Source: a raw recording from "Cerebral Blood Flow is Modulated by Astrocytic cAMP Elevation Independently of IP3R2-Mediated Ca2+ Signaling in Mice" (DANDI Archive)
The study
Astrocytes wrap the brain's blood vessels. The authors ask whether raising astrocyte cAMP changes vessel diameter, and whether that needs calcium release through IP3R2. bPAC, an enzyme that makes cAMP under blue light, was expressed in mouse cortical astrocytes; control mice, IP3R2 knockouts, startle and whisker stimulation are comparisons.

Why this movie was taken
It is one of many recordings, from the comparison group for the bPAC mice. Male, 12 weeks, awake; the file's strain field names an Itpr2 mutant line, but the caption says only control, so genotype is unsure. Somatosensory cortex from above, one-photon macroscope. Albumin-mScarlet labels plasma, so surface vessels are bright. Left: fluorescence. Right: smoothed change from the first 14 s (grey none, white brighter, black dimmer, ±5%). Bright lines on both walls mean widening, dark lines narrowing, one of each movement; slow even brightening can be bleaching background. Blue light 14.2-15.2 s; dimming of all vessels then is light leak. 150 frames, 0-89.4 s, about 0.6 s apart, each averaging 3 raw frames; excerpt of a longer recording. Small sideways shifts were corrected and broad brightness changes divided out. Scale not recorded.

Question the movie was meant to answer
In a control mouse, do surface vessels change in width around or after the blue-light pulse, and if so which, when and in what direction?

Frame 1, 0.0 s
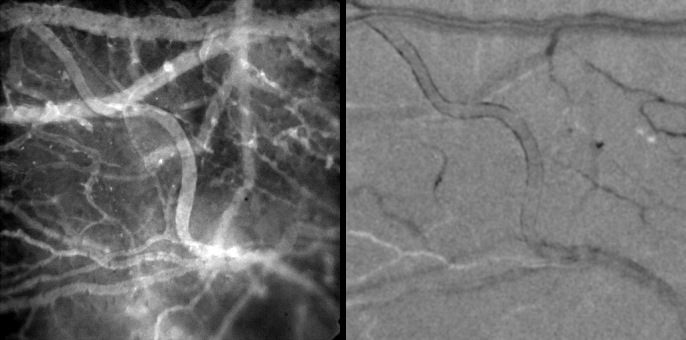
The pial vessels on the surface of an awake mouse's somatosensory cortex appear here through albumin-mScarlet in their plasma; the smooth muscle around them and the astrocytes beneath are not labelled. The smooth, even-calibre vessel winding across the broader trunks is probably a pial artery, and the wide, mottled trunks, fed by tapering tributaries, are probably veins. Arterial smooth muscle sets calibre: calcium and myosin activity contract it, while signals from neurons, endothelium and astrocytes can relax it. In awake animals, arteries also widen and narrow spontaneously (vasomotion) and with arousal or movement.

The study uses bPAC to raise astrocyte cAMP with blue light. This comparison animal, whose genotype is uncertain, tests whether the light pulse at 14.2 s, or spontaneous activity, changes width without that intended drive.

At the start the artery is slightly narrower than its own average over the first 14 s, since dark lines run along both walls for much of its length. Thin branches toward the opposite side of the field are dark too, consistent with lower calibre or plasma signal. The lower branches include a bright strand, so the network is not uniform. Vessel tone is therefore probably already fluctuating before any light arrives.

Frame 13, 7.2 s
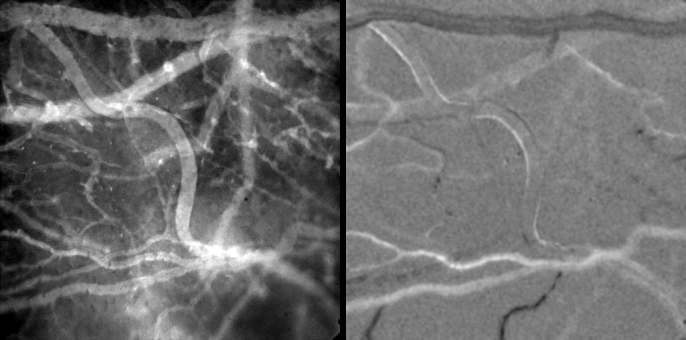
The pial artery widens by about 6% before any blue light arrives, so its tone varies without the stimulus. The narrowing at the start is gone by 1.2 s, calibre stays near its average until almost 5 s, and by 6 s both walls brighten along much of the winding segment. Partial smooth-muscle relaxation, from vasomotion or an arousal change, would fit; neither muscle calcium nor behaviour is shown. At 7.2 s one wall dominates and the brighter side switches along the vessel, yet calibre is still about 5% above average and the tissue alongside has hardly moved. The artery is therefore still dilated, with one wall moving out more than the other.

The broad veins and thin branches behave differently: their whole lumens flip between dim and bright within about a second. The lower trunks are dim at 6 s and bright at 7.2 s, while a branch below them does the reverse. Passing red cells probably displace labelled plasma and absorb light, so the dark branches in the first note need not have been narrower.

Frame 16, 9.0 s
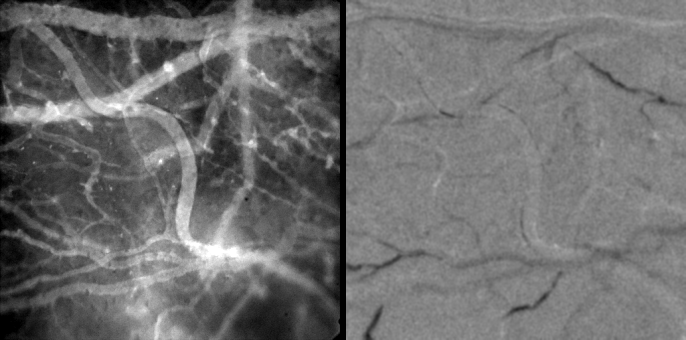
The artery's slight widening fades before any blue light arrives, so its calibre returns close to its own average. At 7.8 s the upper segment still has brightened walls. By 9.0 s these are almost gone, leaving only short dark lines at the bend and near the lower end, some opposite faint brightening, which fits a small displacement better than narrowing. Smooth-muscle tone probably recovered within about 3 s, as brief vasomotion or an arousal change would allow.

The veins keep changing in plasma content rather than calibre. The lower trunk goes from bright to slightly dim, and the thin branch opposite the artery's bend goes from bright at 7.8 s to dark at 9.0 s. The uppermost vein now carries a bright lane beside a dim one, probably tributary streams of differing red-cell content flowing side by side, though displacement could add to this. Two branches below the lower trunk stay dark throughout, so not every branch flips within a second, as I implied; slow or red-cell-packed flow is a possible reason.

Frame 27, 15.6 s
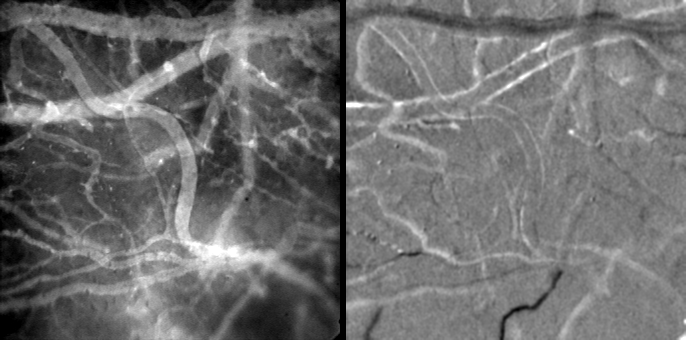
The artery contracts and starts to relax before the pulse, then overshoots its baseline just after it. At 11.4 s one wall is bright and the other dark at near-average calibre, mostly displacement, but by 13.2 s both walls are dark and the upper segment is almost 9% narrower, so smooth muscle has probably contracted spontaneously. Calibre is already recovering at 13.8 s, before the light, and climbs to about 6% above average at 15.6 s. This widening may therefore be the next upswing of the same fluctuation.

The broad oblique trunk behaves differently. Still at baseline at 14.4 s, it widens by 2-3% at 15.0 s and by roughly 4-9% at 15.6 s, well beyond its earlier swings of 2-3%. This change starts with the pulse. Relaxation of its wall, or passive distension if the light startled the mouse and raised pressure, could explain it; defocus alone would blur the edges without moving them apart this much. Behaviour is not recorded.

Plasma content still alternates: the uppermost vein goes from bright at 13.2 s to dark. The larger branch below the lower trunk clears mostly by 11.4 s and is dark again at 15.6 s, so its persistent darkness noted earlier was temporary.

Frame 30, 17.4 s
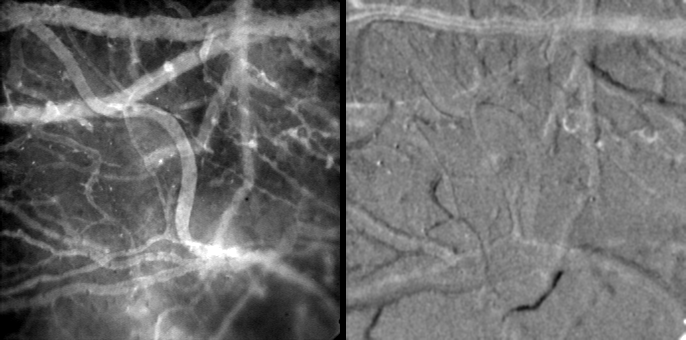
The widening seen just after the pulse does not last in either vessel. The winding artery is still about 5% wide at 16.2 s, then back near baseline by 16.8-17.4 s. The oblique trunk subsides over the same interval, leaving under 1% at 17.4 s, about 2 s after the light ended. The two need not share a cause: the artery was already relaxing before the light, whereas the trunk began to widen with it. A brief light-linked or startle-linked relaxation or pressure rise would fit the trunk; neither shows a sustained response to light.

I called the oblique trunk a vein, but its lumen stays steady while the veins flicker, so it may be an artery. Against that, its walls followed the winding artery's swings before the pulse only weakly, so its type is uncertain.

Plasma content still varies elsewhere. The uppermost vein turns from dim to bright by 16.2 s. A thin vessel crossing the oblique trunk brightens sharply at 16.2-16.8 s and clears by 17.4 s, probably as a plasma-rich, red-cell-poor stretch passes. Opposite the artery's bend, a tributary darkens at 17.4 s, as red-cell-rich blood would cause.

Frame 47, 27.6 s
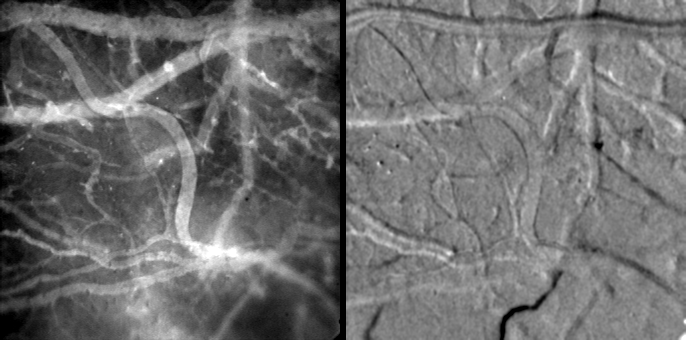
The winding artery keeps oscillating after the pulse instead of holding a steady calibre. Its upper segment narrows by about 5% at 18.6 s, widens by 4% at 20.4 s, narrows by 3% at 22.8 s, widens by 4% at 25.2 s and is 5% narrow again at 27.6 s. One cycle roughly every 5 s fits spontaneous vasomotion, reported at 0.05-0.25 Hz in awake mouse cortex (PMC12361817). At 22.8 and 27.6 s the dark line follows only the inner side of the bend; that wall moves in while the outer wall and nearby tissue barely move, so this is lopsided narrowing more than displacement. The oblique trunk stays within about 2% of baseline from 18.6 s.

Plasma content changes far more. At 21.0 s a tributary carries a bright stream that stays a narrow lane as it enters the lower trunk, then turns dark by 22.8 s; this supports side-by-side, unmixed flow in a vein. The thin vessel crossing the oblique trunk goes dark, bright at 24.0 s, then dark again by 25.8 s, and a junction on the vertical trunk, bright until 24.0 s, is dark at 27.6 s. Alternating plasma-rich and red-cell-rich blood probably explains these swings without any change in vessel tone.

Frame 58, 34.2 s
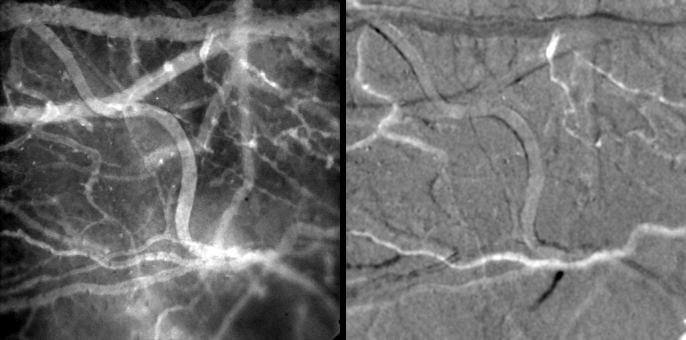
The winding artery contracts and stays narrow, while a plasma-rich stretch of blood runs through the lower trunk just before 34.2 s. Its upper segment is 8-10% narrower at 28.8 s, partly relaxes by 30.6 s, reaches 9% again at 32.4 s and is still about 5% narrow at 34.2 s. One wall moves in most while neighbouring tissue barely moves, so displacement does not account for it. Longer smooth-muscle contraction is plausible, beginning 12 s after the pulse; its trigger is unknown, and a slight sideways shift of the oblique trunk then hints that the mouse may have moved. The artery's lumen also brightens, probably from plasma content or focus.

At 33.0 s a lower side tributary is bright and the trunk still dark; 1.2 s later one narrow bright lane runs from that tributary through the trunk into the upper of two branches beyond. This order gives a flow direction and again supports unmixed streams. A separate branch network and the thin vessel crossing the oblique trunk brighten in the same interval, so a brief shared change in flow is possible, though coincidence is too.

In the branch below the trunk, the dark column clears from its far end toward the junction over about 6 s, as a red-cell-packed plug draining slowly into a vein would.

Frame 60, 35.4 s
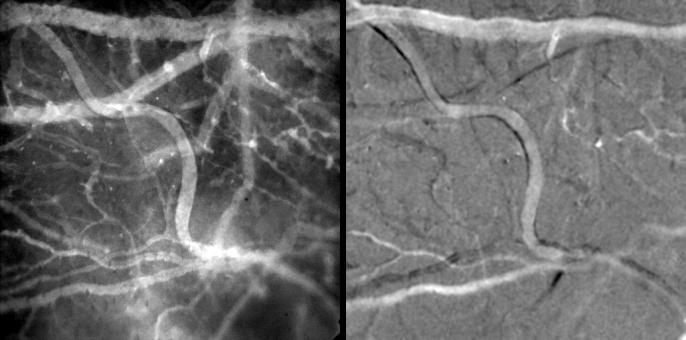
Plasma-rich blood drains out of one set of veins while it fills others. The lower trunk's bright lane fades by 34.8 s, but the branch beyond it stays bright until 35.4 s, so washout follows the flow direction I inferred. A neighbouring tributary then brightens progressively to the junction. The uppermost vein brightens first as a lane, strongest near the artery's upper end, then across its width by 35.4 s. The network opposite the artery's bend darkens within 1.2 s, so a change in flow shared by all vessels looks less likely than separate streams with different red-cell content.

The winding artery remains contracted, about 6-8% narrower along its upper segment and bend at 35.4 s. Dark edges persist and briefly run along both walls where it crosses the oblique trunk, whose own width is only about 2% down. This narrowing has now lasted nearly 8 s, longer than the brief swings before and just after the light, so it is more than one vasomotion cycle. Its lumen also brightens within about a second, too fast for bleaching, so plasma content or focus changes as well. Starting 12 s after the light, the contraction cannot be tied to it from one pulse.

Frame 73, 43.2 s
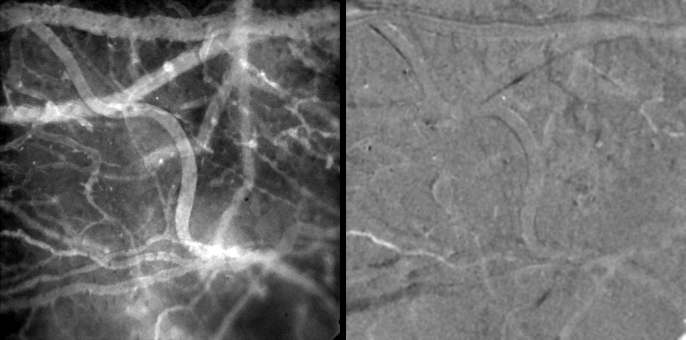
The winding artery relaxes gradually from its longer contraction. The upper segment is still about 6% narrow at 37.2 s, reaches baseline at 40.8 s and, after a small renewed dip, is 2% narrow at 43.2 s. The contraction therefore lasted about 12 s and left no lasting change 28 s after the pulse. Its lumen loses most of its extra brightness between 35.4 and 36.6 s, which rules out bleaching for that swing, yet the narrowing outlasts it, so the two probably have different causes. The trigger is not shown; the oblique trunk, about 2% narrow with a short dark edge, changes far less.

The veins shift from plasma-rich to more red-cell-rich blood. The uppermost vein loses its brightness by 39.6 s. The lower trunk clears from its upstream end at 37.8 s, refills by 39.6 s, then darkens upstream by 43.2 s. Its side tributary becomes beaded at 37.8 s with dark blood downstream, probably red-cell clusters separated by plasma gaps.

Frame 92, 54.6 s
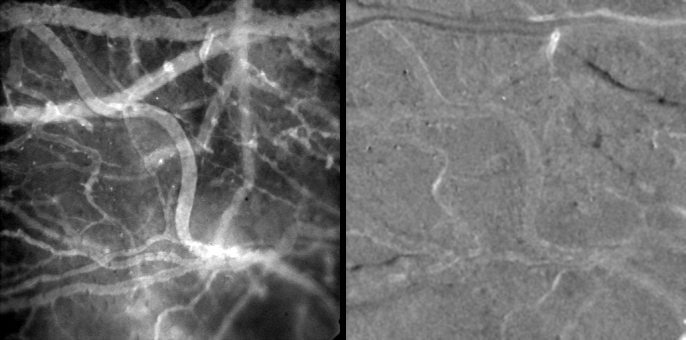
The winding artery resumes its brief swings in tone nearly 40 s after the pulse, with no sustained change in calibre. Its upper segment is 5% wide at 46.8 s, more than 7% narrow at 48.6 s and 6% wide at 52.2-52.8 s, falling to 2% by 54.6 s. The dark edge is mainly one-sided at 49.2 s, but the walls really draw together and nearby tissue holds still, so this is contraction, not displacement. Spontaneous vasomotion or arousal is plausible. The oblique trunk's dark edge weakens, so its slight narrowing is reversible.

Plasma content still varies more. The thin vessel crossing that trunk brightens at 45.0 s and again strongly at 51.0 s; its narrow extension then clears first, suggesting flow toward the uppermost vein. The nearby diagonal branch, partly dark at 51.6 s and bright at 52.8 s, is dark by 54.6 s, probably as red-cell-rich blood arrives. The lowest branch fills a lane through the lower trunk at 45.0 s, again favouring unmixed venous streams.

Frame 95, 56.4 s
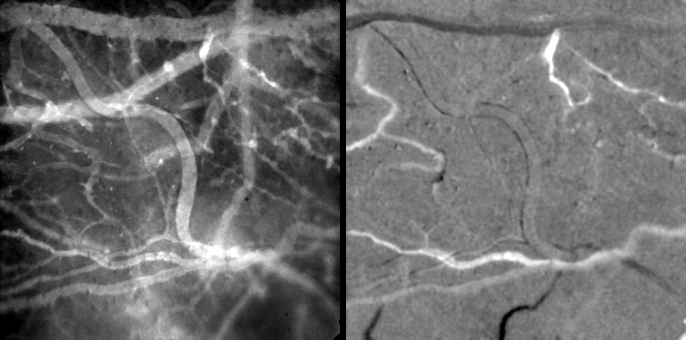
Plasma-rich blood fills several veins almost together while the winding artery narrows. The front appears in a side tributary at 55.2 s, crosses the lower trunk by 55.8 s and reaches the upper branch beyond by 56.4 s, repeating the flow direction inferred earlier. From 55.8 s the network opposite the artery's bend, the thin vessel crossing the oblique trunk and the diagonal branch, dark at 54.6 s, also brighten. A shared flow change, perhaps with movement or arousal, is again plausible. It is not uniform: the branch below the trunk darkens from its far end toward the junction, and the uppermost vein darkens, as red-cell-rich blood would cause.

The artery swings from almost 3% wide at 55.2 s to nearly 6% narrow at 56.4 s. The dark edges lie mostly on the bend's inner side, paired where the bend begins, but the walls close in by far more than the tissue moves, so brief smooth-muscle contraction is the better reading than displacement. A neighbouring thin vessel gains similar dark lines and may narrow too.

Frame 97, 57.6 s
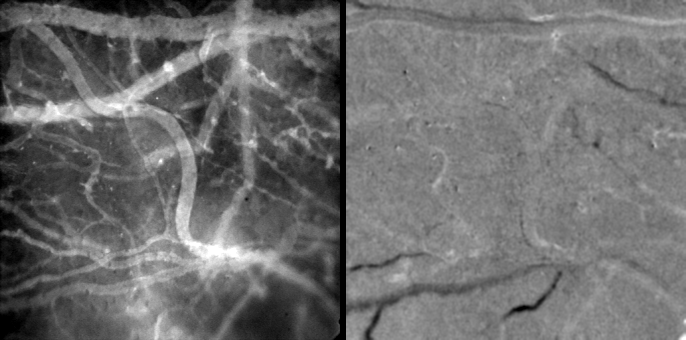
Plasma-rich blood leaves several veins within about 1.2 s, and its washout shows how they drain. Opposite the artery's bend, the network clears from its finer branches at 57.0 s while the segment beside the uppermost vein stays bright. A bright lane then runs along that vein's near wall, only on the side leading away from the junction, so the network probably drains into it unmixed. The thin vessel crossing the oblique trunk likewise loses most of its far loop before its wide end, supporting flow toward the uppermost vein. The lower side tributary darkens upstream by 57.0 s, while the trunk and branch beyond clear only by 57.6 s; the lowest tributary then turns dark as red-cell-rich blood probably arrives.

The winding artery relaxes from about 6% narrow to baseline within the same 1.2 s, leaving a short one-sided dark line near its lower end. The narrowing was therefore a brief swing in tone, like those before the light, and not a sustained contraction 42 s after the pulse.

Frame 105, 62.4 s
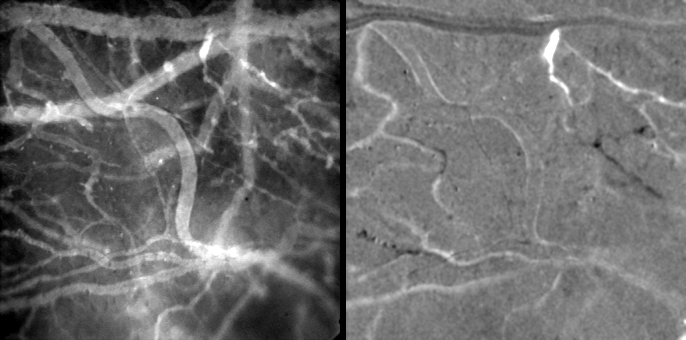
Small veins receive a new run of plasma-rich blood, while the winding artery widens twice. Its upper segment is about 4% wide at 59.4 s, back at baseline at 60.6 s and about 6% wide by 62.4 s, with clearer paired bright walls. Further along, the bright wall is single and switches sides around the bend, but calibre rises there too by 3-4%, so one wall moves more than the other. Vasomotion or arousal is plausible; 47 s after the pulse, this is no light response.

In the branch below the lower trunk, the dark column shrinks toward the junction over about 3 s and clears by 61.2 s, again as a draining red-cell-rich plug would. The side tributary fills at 58.8 s, clears upstream first, then refills from one feeder while its neighbour stays dark. The thin vessel crossing the oblique trunk stays strongly bright from 60.0 s, and the uppermost vein's dark stretch ends near its mouth, consistent with plasma-rich inflow there. The neighbour's dark beads barely move between 61.8 and 62.4 s, so passing red-cell clusters are less certain.

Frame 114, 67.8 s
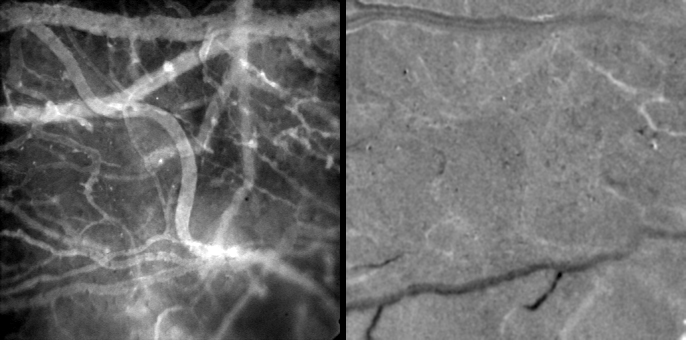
Red-cell-rich blood moves through the lower veins, and this time a whole plug can be followed. In the branch below the lower trunk, darkness appears at the far end at 64.8 s, reaches the junction by 66.0 s and then clears from the far end, so this branch probably drains into the trunk. The trunk carries a bright lane at 66.0 s. By 67.2 s the lowest tributary sends dark blood into the trunk, and by 67.8 s it reaches the upper branch beyond, again supporting the inferred flow direction.

The winding artery's widening peaks at 6-7% at 63.0 s, falls below 2% by 64.2 s, returns to 3% at 66.0 s and is within about 2% of baseline at 67.2-67.8 s, 53 s after the pulse. At 66.0 s its lower end has opposed bright and dark edges, so some displacement adds to the real width change. The thin vessel crossing the oblique trunk and the network opposite the bend brighten again with it, so a recurrent pressure or movement change could accompany vasomotion. The oblique trunk instead brightens at 64.8 s and still does not share the winding artery's swings, which weakens the case that it is an artery.

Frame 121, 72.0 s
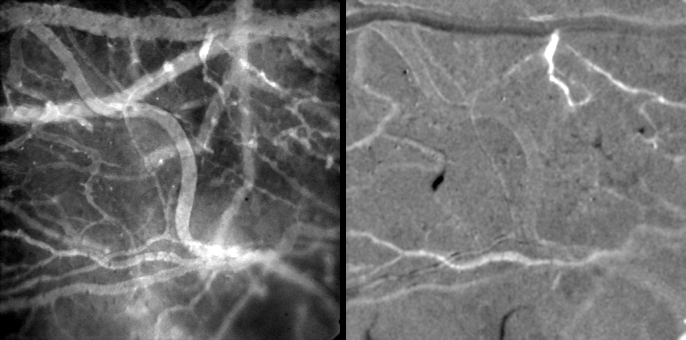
Several small vessels now swap plasma-rich and red-cell-rich blood in a repeating sequence. At 68.4 s the side tributary fills and a hooked venule in the network opposite the artery's bend darkens; at 69.0 s the lower trunk brightens, leaving only the venule's lower end dark. By 70.8 s this has largely cleared, and 71.4-72.0 s nearly reproduces it, as does the vessel crossing the oblique trunk. Chance plugs would hardly recur so alike, so rhythmic flow or pressure is likelier. It may be a breathing or heartbeat rhythm sampled too slowly, or an instrument cycle, so the earlier "shared" filling events are less secure; the order of filling still gives the same flow directions. The branch below the trunk does not repeat: its dark column shrinks toward the junction by 69.6 s, then turns bright, still fitting drainage.

The winding artery widens by about 4% at 69.0 and 72.0 s, in step with the lower trunk's filling, and is 2% narrow between them. Arterial oscillation could be modulating flow here, though its earlier swings were not locked to venous plasma. Its walls do separate, so focus alone does not explain this; sustained widening is still absent 57 s after the pulse.

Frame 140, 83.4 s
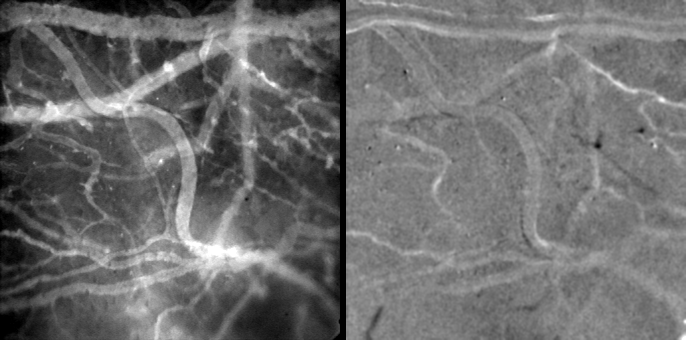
The winding artery widens for longer than usual, while plasma-rich blood moves out of one small vessel and into the uppermost vein. After small swings at 73-77 s, its upper segment stays 4-6% wide from 78.0 to 82.2 s and its bend 2-5%, then returns to baseline by 83.4 s. Mainly one wall moves outward along the upper segment and bend, but the gap between walls grows, so partial smooth-muscle relaxation fits better than displacement. Coming more than a minute after the pulse, it is probably spontaneous or arousal-related.

The thin vessel crossing the oblique trunk fills into its finer loops by 73.8 s, then loses most of its brightness by 75.6 s, its wide end last, consistent with drainage into the vein. The vein turns from dark to bright, though dark lanes return upstream before 83.4 s. The diagonal branch goes dark at 75.6 s, then refills.

At 81.6 s the hooked venule darkens as the side tributary and lower trunk brighten, but 78.0 s lacks this pairing, so the regular shared rhythm I proposed is not sustained.

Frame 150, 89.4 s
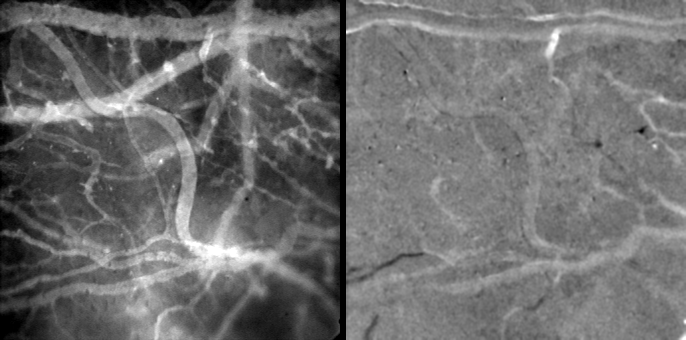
The winding artery is still oscillating at the end of the excerpt, 74 s after the pulse, without a lasting change in calibre. Its upper segment widens by about 5% at 87.6 s, is within 2% of baseline at 88.2 s and is 3% narrow at 89.4 s, when faint dark edges replace the bright one. The wall spacing itself changes, so this is a brief swing in tone more than displacement. Similar swings occurred before the pulse, so the artery's widening at 15.6 s is not distinctive. Its contraction at about 27.6-39 s was longer, but began 12 s after the light and has no shown cause. The oblique trunk's widening at 15.0-16.8 s is the clearest candidate light or startle response, as that vessel never changed so much again.

Plasma content keeps alternating. The lower trunk and the upper branch beyond brighten together by 86.4 s, dim at 87.6-88.2 s and refill by 89.4 s, while the lower branch is brighter at 87.6 s, as separate venous streams would allow. The thin vessel crossing the oblique trunk fills from 86.4 s; by 89.4 s its loop fades while its wide end brightens, again consistent with drainage into the uppermost vein.

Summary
Arterial smooth muscle sets pial artery calibre, while veins collect blood whose mix of labelled plasma and light-absorbing red cells varies. Here the winding vessel, almost certainly an artery, oscillated throughout: its upper segment swung between about 9% narrower and 7% wider than its average, often once every 4-6 s. It narrowed at 0 and 13.2 s and widened at 6.6 s, all before the light. Often one wall moved most, but the wall spacing changed while nearby tissue hardly moved, so this was tone more than displacement. The artery also stayed about 5% narrow on average at 27.6-39 s, then recovered, and 4-6% wide at 78.0-82.2 s. The broad oblique trunk, whose type is uncertain, widened once, by roughly 4-9% at 15.6 s.

Plasma content changed strongly in the veins and small vessels. They repeatedly filled with plasma-rich blood and cleared within one to a few seconds, often as separate lanes, without following the artery's width. The order of filling suggested drainage from side tributaries through the lower trunk.

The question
The movie answers this partly. Two vessels widened around the pulse. The winding artery was about 6% wide at 15.6 s, but it was already recovering from a narrowing at 13.8 s, and equal swings came before the light and long after, so this is probably vasomotion. The oblique trunk was at baseline at 14.4 s, widened from 15.0 s, peaked at 15.6 s and was back by 17.4 s; it never changed as much again. That is the best candidate for a response without bPAC, to light itself or to startle. One pulse cannot prove it, but in a second control mouse of this dataset (rec_16130385) an artery-like vessel widened by 13-18% with the same timing, whereas the vessels measured in two other control recordings did not. The artery's contraction at 27.6-39 s began 12 s after the light ended and has no shown cause. No vessel kept a changed width to the end. Light leak hampers measurement during the pulse, behaviour is not recorded, and genotype is uncertain, so IP3R2 dependence is untested.

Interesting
1. Two vessels, two behaviours. The winding artery cycles continually (6.6, 13.2, 52.2, 56.4 s), within the 0.05-0.25 Hz range of vasomotion in awake mice (PMC12361817), while the oblique trunk moves strongly only at 15.0-16.8 s. Fairly confident of the difference, unsure of the cause; test with repeated pulses, sham light, movement recording and an artery marker.

2. Side-by-side streams. The uppermost vein carries bright and dim lanes at 89.4 s, and lanes follow tributaries into the lower trunk at 21.0 and 34.2 s. Tributary blood probably stays unmixed, so dye change need not mean width change. Fairly confident; test by tracking labelled red cells at high speed.

3. Slow dark columns in one branch. Below the lower trunk, darkness present at 27.6 s clears toward the junction over about 6 s, and a plug passes at 64.8-66.0 s. Red cells may pack or aggregate when flow slows. Tentative; test with local velocity and pressure measurements, and by checking whether stalled capillaries lie upstream.

